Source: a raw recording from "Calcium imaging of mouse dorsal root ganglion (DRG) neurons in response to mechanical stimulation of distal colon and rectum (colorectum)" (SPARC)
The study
The authors image whole mouse DRGs ex vivo, still connected to the colorectum, while stimulating it mechanically (distension, mucosal shear) and chemically, to characterize colorectal afferents and map their positions in thoracolumbar and lumbosacral ganglia.

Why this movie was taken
It is one of many recordings, made to survey responses across ganglia and stimuli; it was not chosen for what it shows. T12 ganglion, female mouse, 25.1 weeks, saline group. VGLUT2 sensory neurons express GCaMP6f (brighter when calcium rises); only a small share of a ganglion's neurons serve the colon. The stimulus, read from the file name, is probably graded distension (steps from 15 to 60 mmHg); onset times are not recorded. Top: widefield fluorescence, reduced in size. Bottom: same field, aligned, each spot's rise over its baseline relative to its surroundings (black none, white 4%), lightly smoothed; it hides field-wide changes, and focus shifts, movement, debris or dust can light it up. 175 frames, one in 12 of 2100, so brief events can be missed. No time stamps (complete recordings of this series last about 30 to 35 s); scale unknown.

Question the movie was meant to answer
Does calcium change in any neurons of this ganglion during the recording and, if so, where, when and for how long?

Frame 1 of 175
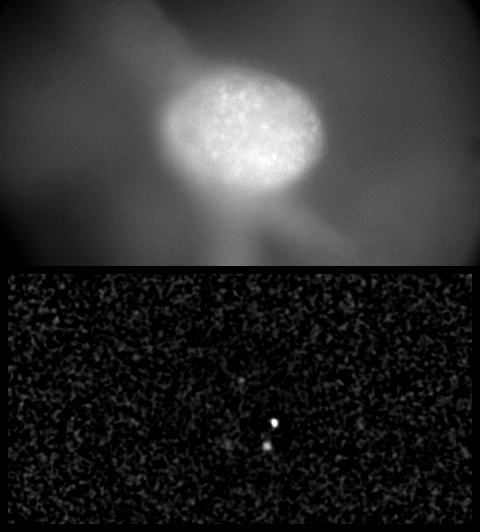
The system is a whole T12 dorsal root ganglion, the oval body with nerve trunks leaving at its two ends. It is packed with pseudounipolar sensory somata, and the brighter grains across it are probably VGLUT2 neurons with GCaMP6f at rest, blurred together with out-of-focus cells. Each neuron sends one axon branch to the periphery and one to the spinal cord. When colorectal stretch opens mechanically gated channels in an ending, spikes travel along the axon and can invade the soma, where voltage-gated channels admit calcium and GCaMP6f brightens. Calcium then clears over hundreds of milliseconds to seconds. Distension, probably in pressure steps, would test which of the few colonic afferents here respond, and at what load.

The ganglion is not silent at the start. One compact, soma-like spot is well above its baseline and a neighbour is moderately raised, both toward the nerve trunks at the lower end; two fainter spots, one central and one near the lower margin, are marginal. The rest stays at noise level. The two clear spots are probably neurons whose calcium was already high, from spontaneous or earlier firing or from a stimulus already under way. One frame cannot separate these or exclude a focus shift; a smooth decay would favour calcium.

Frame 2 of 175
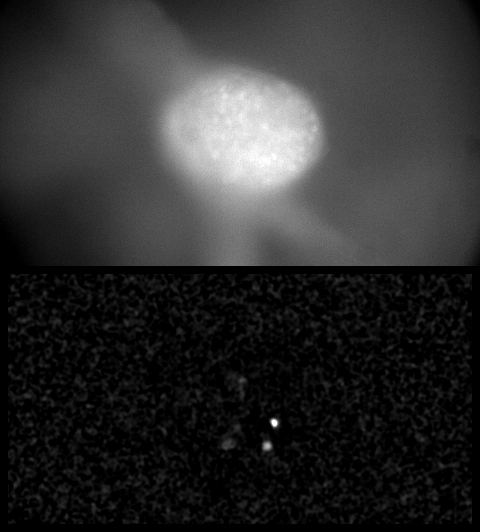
The two active neurons hold their calcium above baseline, with no visible decay. If this recording is complete, the interval is only about 0.2 s. A soma emptying after a single spike would probably have dimmed a little by now, though DRG somata can clear calcium more slowly, so the plateau fits continued firing or slow clearance after a burst. Both spots stay compact and in place. That weakly favours cells over drifting debris but does not exclude a steady focus offset.

The faint patch near the lower margin now stands out as a broader, soma-sized area, and the central one has a dim extension. Background noise has dropped across the whole field, including outside the ganglion, so these patches may be easier to see rather than newly active. Blurred edges suggest deeper cells, or slight tissue movement. No other neuron clearly joins in, and nothing yet ties this activity to distension.

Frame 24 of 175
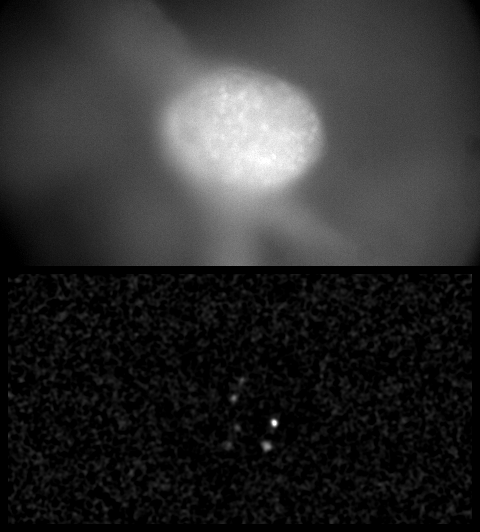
A small neuron beside the faint lower-margin patch is probably firing intermittently. Its calcium peaks near frames 6, 18 and 22, with a silent pause around 12 to 14, and the third transient is still fading now. The first falls to background in under a second, if the recording is complete, which suits one spike or a short burst: in mouse DRG somata GCaMP6f can resolve single spikes and recovers within 1 to 2 s [PMC6513768]. The neighbouring patch does not rise and fall with it, which argues against tissue movement.

Just below the faint central spot, another compact spot strengthens steadily from 22 to 24, so it is probably a neuron that has begun to fire.

The brightest neuron has stayed high for over 4 s, longer than the calcium of one spike should last, which favours sustained firing, although the display ceiling hides some decay. Its neighbour sags around frames 9 to 13, then partly recovers, and a much weaker signal comes and goes in the upper half around 16 to 21. These separate timings look more like unsynchronised firing than a shared response to a distension step.

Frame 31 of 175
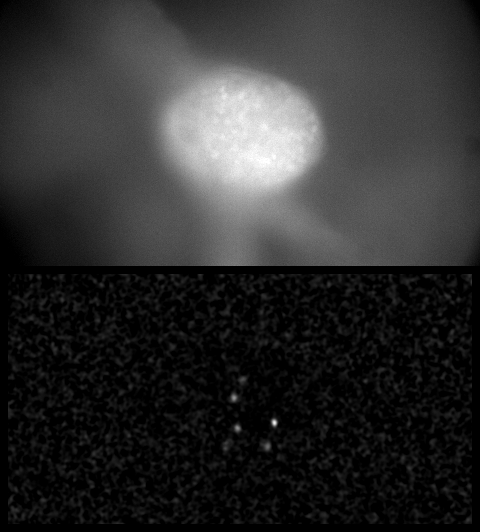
The intermittently active neuron fires again. Its calcium sinks to background by 28, then climbs through 30 and 31. After peaks near 6, 18 and 22, its intervals already range from under 1 s to over 2 s if the recording is complete, which points to irregular bursting rather than pacemaking.

The compact spot below the faint central one is now a better candidate neuron: it persists, weakens around 26 to 27, then strengthens through 31, as expected if new spikes add calcium before the earlier load is cleared.

The two cells that were high from the start now decline. The brightest loses nearly a fifth of its signal over these frames, while its neighbour holds until about 29 and then drops by a quarter in two frames, probably because firing slows in each. Two cells therefore lose calcium while two gain it. The ganglion's fine texture stays equally sharp and almost still, so separate firing explains these opposite changes better than a focus shift or tissue movement. A shared distension response is not evident.

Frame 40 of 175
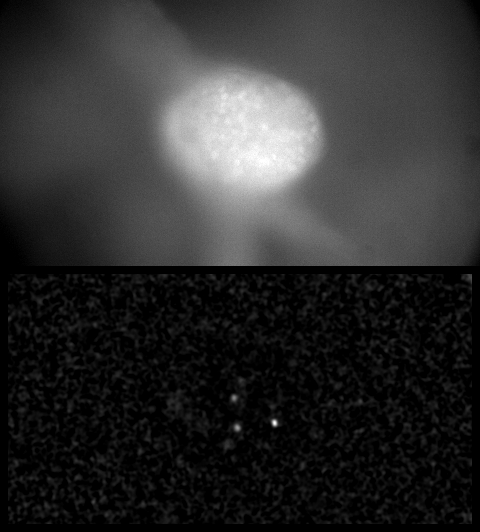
The brightest neuron's neighbour falls silent. Its signal, high since the start, slides from 29 to near background by about 37 and has not recovered by 40, a fall of about 1.5 s if the recording is complete. That matches the 1 to 2 s recovery of GCaMP6f in mouse DRG somata [PMC6513768] after firing stops. The brightest neuron stays high throughout.

The intermittently active neuron beside the lower-margin patch does the opposite: it peaks near 32, 37 and 40 and keeps calcium well above background in between, so its bursts now come before the previous load has been cleared. The central compact spot dips around 35 to 36 and recovers by 38 to 39, while a faint spot appears beside the brightest neuron from about 34 to 40, a possible weakly active cell.

A diffuse patch, broader than one soma, emerges on the opposite flank of the ganglion by 39. It could be deep, out-of-focus neurons or a slight change in the tissue there; it has no soma outline. No clear group of neurons switches on together, as a distension response might.

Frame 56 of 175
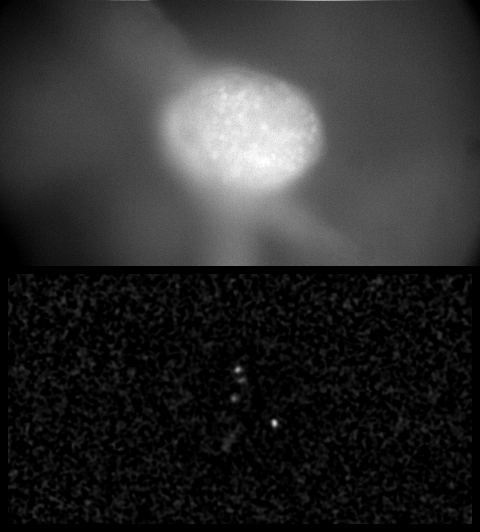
The intermittently active neuron near the lower-margin patch fires its strongest burst so far. Its calcium sinks low at 43, climbs for about a second to a plateau at 47 to 50 and is mostly cleared by 53, if the recording is complete. A climb that long suggests repeated spikes adding calcium faster than it is removed. The brightest neuron's former neighbour stays near background.

The central compact neuron moves out of step with it, fading from 43 to near background at 52 and returning by 56. By then another compact spot has risen above the faint central one, from nothing at 52 to a clear peak at 56, probably a newly active neuron.

The brightest neuron stays high until about 53, then begins to lose calcium, down by about a fifth at 56. The diffuse flank patch fades by 55 without resolving into somata, which still suits deep cells or a small tissue change. These staggered changes do not resemble a common distension response.

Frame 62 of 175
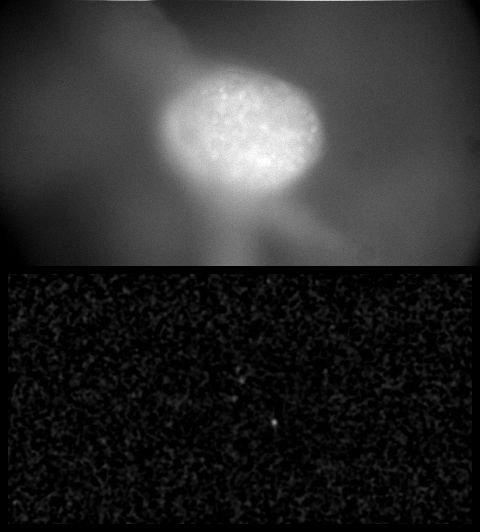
The newly seen upper central cell behaves like a neuron clearing calcium after a short burst. Its signal is still near its peak at 57, then falls to under half by 62. A decline of about a second, if the recording is complete, suits calcium extrusion plus GCaMP6f's own decay, and persistence over several frames makes a real soma likelier than noise.

The intermittently active neuron beside the lower-margin patch adds a small, brief transient at 59 to 60, gone by 62, about 2 s after its strong burst. A few spikes would explain it.

The brightest neuron continues the decline that began near 54 and is clearly dimmer by 62, probably because its firing is slowing. The central compact neuron fluctuates but stays active, while the lower-margin patch sinks towards noise and the faint central spot holds steady. Different cells change in different directions and the ganglion's texture keeps its sharpness, so a focus shift is an unlikely cause. No new group of neurons is recruited, and no distension response is evident.

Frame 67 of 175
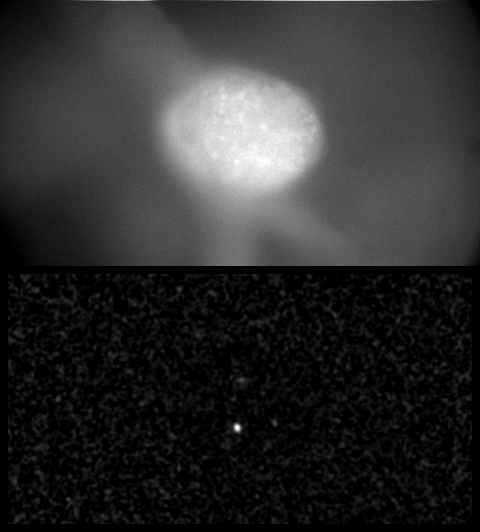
The intermittently active neuron, in the lower half of the ganglion across from the brightest one, fires its strongest burst yet. Its soma is near background at 63, rising at 64, clear at 65 and near the display ceiling at 66 and 67. If the recording is complete, that climb takes roughly 0.4 s. Single spikes give quicker, separable transients in DRG somata [PMC6513768], so two or more closely spaced spikes are likely, though the sparse, smoothed frames cannot count them. A matching grain brightens in the raw fluorescence while surrounding grains look unchanged, which makes a focus shift an unlikely cause.

Meanwhile the brightest neuron is down to about a fifth of its starting signal, and the central compact neuron drops to noise level, while the faint central patch persists. The brightest neuron has been dimming for over 2 s, longer than one calcium load should take to clear, so its firing has probably tapered off rather than stopped at once.

The bursting neuron could be a colonic afferent, but its earlier bursts and the unknown stimulus onset leave spontaneous firing equally likely.

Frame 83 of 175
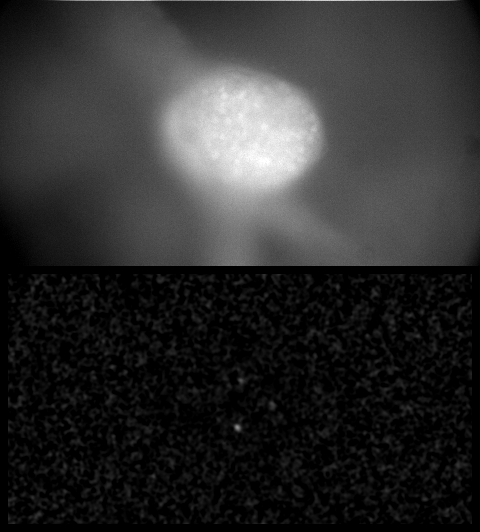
The bursting neuron unloads its calcium quickly and fires twice more. Its signal falls to about a fifth of its peak by 72, in about a second if the recording is complete, then peaks again near 74 and 81 with a return close to background at 78. Repeated filling and emptying of one compact soma suits short spike trains separated by pauses, not passing debris.

The upper central cell repeats its earlier transient almost exactly: it rises from 68, peaks at 73 to the same height as before and is near background by 80. Both of its transients last about 2 s and swell gradually, so they probably reflect brief trains of spikes.

The brightest neuron finishes its decline, reaching background near 76. Its fall took about 4 s in all, slower than the bursting neuron's, so spikes at a falling rate probably kept admitting calcium. The central compact neuron is silent from about 70. The faint central patch persists, and a weak spot grows beside the formerly brightest neuron from about 79. The ganglion's texture is as sharp as before, so these changes look like firing rather than focus drift. No sustained, shared activation marks a distension step.

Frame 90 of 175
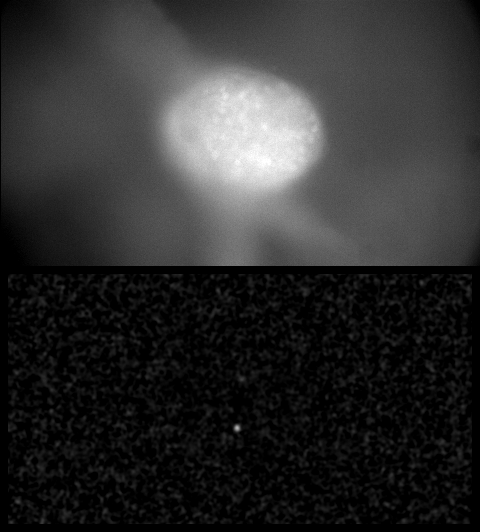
The bursting neuron fires again before its last calcium load is gone. Its signal drops to about a third at 84, rises from 85 and reaches a new peak at 87, then partly falls by 89 and holds at 90. After 67 the cell emptied within about a second, so this incomplete decline probably means that further spikes are admitting calcium while it is being pumped out. Its last four peaks, near 66, 74, 81 and 87, are about 1 to 1.6 s apart if the recording is complete. That is steadier than its earlier firing, but three intervals cannot establish a rhythm.

The weak spot beside the formerly brightest neuron peaks at 86 to 87 and sinks back to noise by 90. The same place lit up faintly around 35, so it may be a second, weakly active neuron. The faint central patch changes little. With only one neuron clearly active, a distension-sensitive afferent remains possible, but spontaneous firing explains this equally well.

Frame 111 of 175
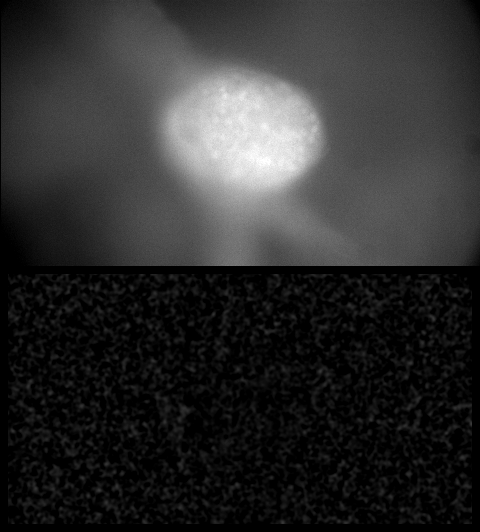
The bursting neuron winds down. After a plateau to about 93 it falls at 96, then adds progressively smaller transients near 98 and 107, each back to low calcium within about a second if the recording is complete. Peaks that shrink from 87 onward suggest fewer spikes per burst, as a fading drive or adaptation would cause. Pauses of about 1 to 2 s between them remain within the range it showed before.

The upper central cell gives a smaller transient at 98 to 100, its third. On the opposite flank a fainter, larger cell probably switches on: its signal emerges near 103, peaks at 108 and is already fading by 111. It occupies one round patch about twice as wide as the bursting soma. A fall that starts within a second of its rise suits a short burst in a large neuron. The tissue jitters by only a fraction of a soma's width here and keeps its sharpness, which is too little to produce it. The faint central patch fades slowly from about 103. No group of neurons is recruited.

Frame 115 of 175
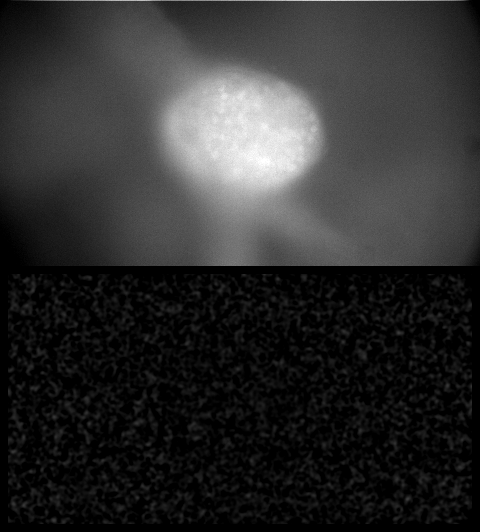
The ganglion falls quiet: from 112 to 115 no neuron rises clearly above the noise, the first such stretch of this recording. The bursting neuron stays at baseline after its small signal at 107, so it has probably fired few or no spikes for over a second, if the recording is complete. Its earlier bursts were separated by similar or longer pauses, so this silence does not show that it has stopped for good.

The large flank cell empties steadily from its peak at 108, to a trace at 112 and background by 115. A smooth fall over a little more than a second is what calcium clearance in a DRG soma would give [PMC6513768], and the tissue shows no matching movement.

If the colon is being distended now, it recruits no visible afferent here. That would not be surprising with so few colonic neurons per ganglion, and deep or weakly firing cells could go undetected.

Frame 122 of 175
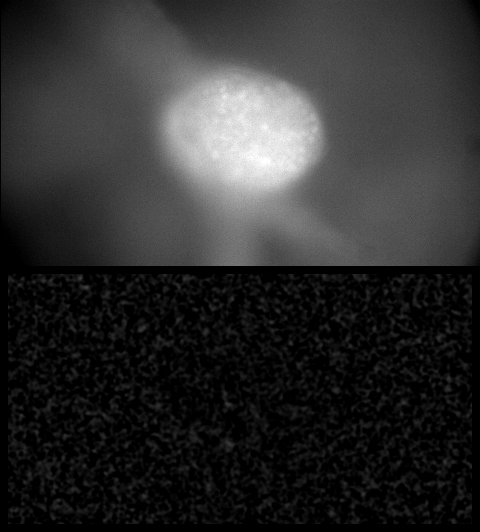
The ganglion stays essentially quiet: no neuron shows a convincing calcium transient, and the bursting neuron does not visibly fire again. It has now been silent for more than 2.5 s since 107, if the recording is complete, longer than any of its earlier pauses, so its drive has probably lapsed, though it may return.

A diffuse patch beside the large flank cell is just visible from about 116, clearest at 119 and still faintly present at 122. It never sharpens into a soma or approaches the strength of the earlier bursts. Around 121 to 122 the lower-margin patch, faintly lit early in the recording, also regains a weak signal. Both could be deep cells admitting a little calcium after one or two spikes, blurred by the tissue above them. The ganglion shifts by less than a tenth of its width and stays equally sharp, but signals this close to the noise could also come from slight tissue changes. No group of afferents is recruited.

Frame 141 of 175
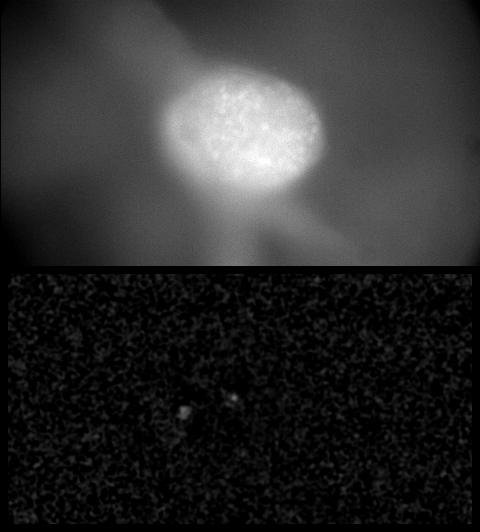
The lull ends as three neurons gain calcium in turn. The upper central cell shows a weak, slow transient from about 127 to 137, highest at 132 to 133 and about half its earlier size. The large flank cell that fired near 108 then climbs from 134 to 141, already higher than before. GCaMP6f reports one spike much faster than this climb of over a second, if the recording is complete, so calcium is probably building up over repeated spikes. Last, the central compact neuron rises from 139 and is well above background by 141; the same site was active from about 22 to 70, so this is probably the same neuron recruited again.

Apart from the weak upper central signal, strong firing has been absent for about 4 s or more. The flank cell grows in place as a compact soma while the tissue stays sharp, which favours a neuron over movement. Staggered recruitment could reflect rising colonic pressure, but a few cells without a known stimulus onset fit spontaneous firing equally well.

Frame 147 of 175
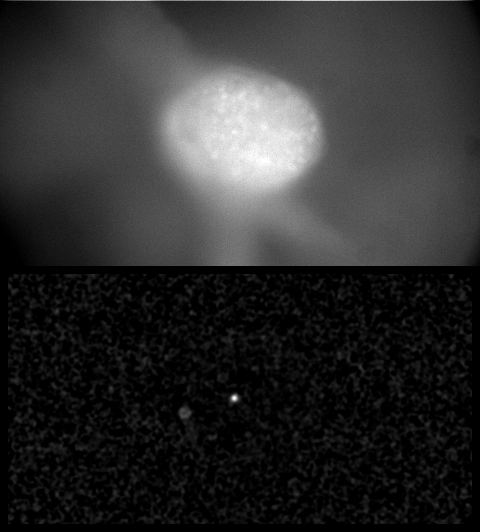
The central neuron is now in a sustained spike train. Its calcium climbs steadily from moderate at 141 to a peak at about 147. From 139 the rise takes over a second if the recording is complete, longer than one spike's transient, so calcium entry with repeated spikes probably outpaces extrusion. Its signal now clearly exceeds the level it reached around frames 30 to 40, so this drive is stronger.

The large flank cell holds its peak through 144, then dips by about a fifth. Its signal has a rim around a dimmer centre, as cytoplasm around a nucleus that largely excludes GCaMP6f would look, which supports a single large soma near focus. A small sideways shift at 146 may exaggerate the dip.

The two cells overlap in activity but differ in onset and course, which argues against one step switching both on together. The ganglion's sharpness changes too little to explain the central neuron's rise. It could be a distension-sensitive afferent or a spontaneous firer.

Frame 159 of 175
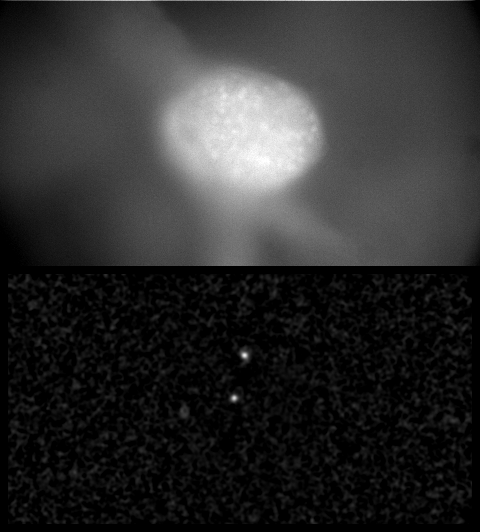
A second strongly active neuron joins the central one, so the ganglion now has two compact somata with high calcium at once. The newcomer, in the ganglion's upper half, is near background through 153, faint at 154 to 155, strong by 157 and still strong at 159. If the recording is complete, it rises in under a second and then holds, which suits a spike train rather than one spike. The faint halo around it by 159 could be scattered light. A much weaker signal came from the same place around 16 to 21, so it may have fired a little before.

The central neuron stays high throughout, falling slowly by about a tenth since 147. It has held for over 2 s, which favours continued firing with some adaptation. The large flank cell keeps a weaker, fluctuating signal that recovers to near its peak at 148 and 153, then declines by 159. The ganglion's sharpness and position stay steady as the newcomer appears, so focus does not explain it.

Staggered, sustained recruitment would fit afferents with different thresholds during rising colonic pressure, but without a stimulus onset, independent spontaneous firing remains possible.

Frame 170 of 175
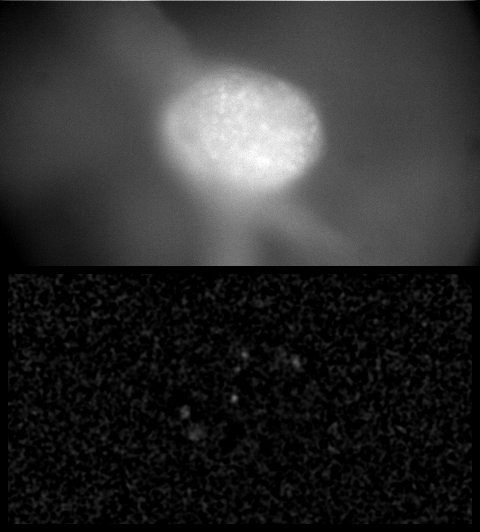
The two strongly active neurons lose calcium together, probably as their spike trains slow. The upper one stays strong to about 161, dims through 163 and 165, and is weak by 168 to 170. The central one falls over the same period but keeps a moderate signal at 170. If the recording is complete, the upper cell's decline takes about 1.5 s, slower than the bursting neuron's emptying after 67, so some spikes probably still admit calcium while it is extruded.

Other cells move the opposite way. The large flank cell dips to 161 and strengthens again from 166. A new neuron toward the opposite upper margin rises from 169 and is clear by 170, and the upper central cell, between the two fading neurons, shows a weak signal from 168, its first since 137. A broad, faint patch beside the flank cell also returns, where a diffuse signal was seen near 119; it has no soma outline and stays doubtful. The ganglion keeps its sharpness, so firing explains these separate rises better than a focus shift.

Falling pressure could quiet two colonic afferents together, but they began firing at different times and no stimulus timing is known.

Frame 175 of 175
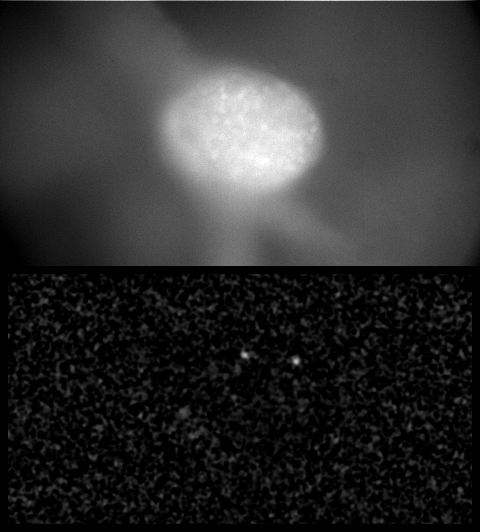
The recording ends with two neurons gaining calcium while a third empties. The spot toward the upper margin strengthens at almost every step from 170 into a bright, compact soma, so it is probably a neuron building up calcium over a short spike train, for over a second if the recording is complete. The upper neuron drops to about a quarter of its earlier peak at 171 to 172, then rises strongly through 175, firing again. The last frame is noisier throughout, so its peak heights are uncertain.

The central neuron keeps fading but is still above background at 174, as expected if its firing is slowing or has recently stopped. Its divergence from the upper cell weakens the idea that falling pressure quieted both. The large flank cell holds a moderate signal to the end, and the upper central cell stays weakly active.

Overall, several neurons show calcium changes lasting from under a second to more than 10 s, at staggered times. Without stimulus timing, distension-evoked and spontaneous firing cannot be separated.

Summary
Sensory somata in this T12 ganglion report spikes arriving along their axons: voltage-gated channels admit calcium, GCaMP6f brightens, and calcium is then extruded. Several soma-sized sites do this at staggered times, each rising by about 2 to 6% over its surroundings. Times assume a complete recording of 30 to 35 s.

The brightest neuron is high from frame 1, declines from about 54 and reaches background near 76 (about 13 to 15 s); its neighbour is high at the start and silent by 37. A lower-half neuron fires about fifteen irregular transients between 6 and 107, strongest at 66 and 87. A central neuron is active from about 22 to 70, and an upper central cell peaks at 56 and 73 with weaker events later. A large flank cell fires briefly near 108. Strong activity is absent from about 110 to 134. Then the flank cell (from 134), the central neuron again (from 139), an upper neuron (from 154) and one near the upper margin (from 169) follow in turn.

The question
Yes, calcium very probably changes in about eight neurons. The strongest are the brightest neuron and its early neighbour, the lower-half burster, the central and upper central neurons, and the upper and upper-margin neurons late on. The large flank cell (103 to 114 and from 134) is fainter but fairly convincing, because it fills one ring-shaped soma outline. The signals are also present in the raw fluorescence, while the tissue stays equally sharp and moves by only a fraction of a soma. Durations run from under a second to over 10 s. The faint central and lower-margin spots, which mainly drift downward, and the diffuse flank patches remain doubtful.

The movie cannot say whether distension caused any response: its onsets are unknown, and no group of neurons switches on and off together. By contrast, in an L6 distension recording from another mouse in this dataset, strongly responding cells share pauses between successive blocks of activity. A second recording named for this T12 ganglion and a T12 mucosal shear recording show staggered activity like that seen here.

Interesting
1. Firing patterns differ between neurons. The brightest holds calcium for about 10 s and then fades over about 4 s, while the lower-half cell empties within about a second and refills at intervals of roughly 0.5 to 2.4 s. DRG somata usually return to baseline 1 to 2 s after a spike [PMC6513768], so this probably reflects sustained versus intermittent drive, although clearance may also differ. Moderate confidence; the display ceiling hides some amplitudes and brief events fall between frames. Test with full-rate traces and simultaneous axon or soma recording.

2. The central neuron is active from about 22 to 70, silent until 138, then active more strongly to the end. The same afferent could have been driven twice, perhaps by separate pressure steps or colonic contractions, or it could fire spontaneously. High confidence that the site is the same, low for the cause. Test by synchronising pressure recording, repeating the steps, and cutting or blocking the colonic nerve.

3. A lull in strong firing from about 110 to 134 precedes serial recruitment of four neurons over about 6 to 7 s. This could be rising load recruiting afferents with different thresholds, or chance. Low confidence, since the stimulus timing is unknown and deep cells could be missed. Test with repeated unstimulated recordings and known pressure ramps.

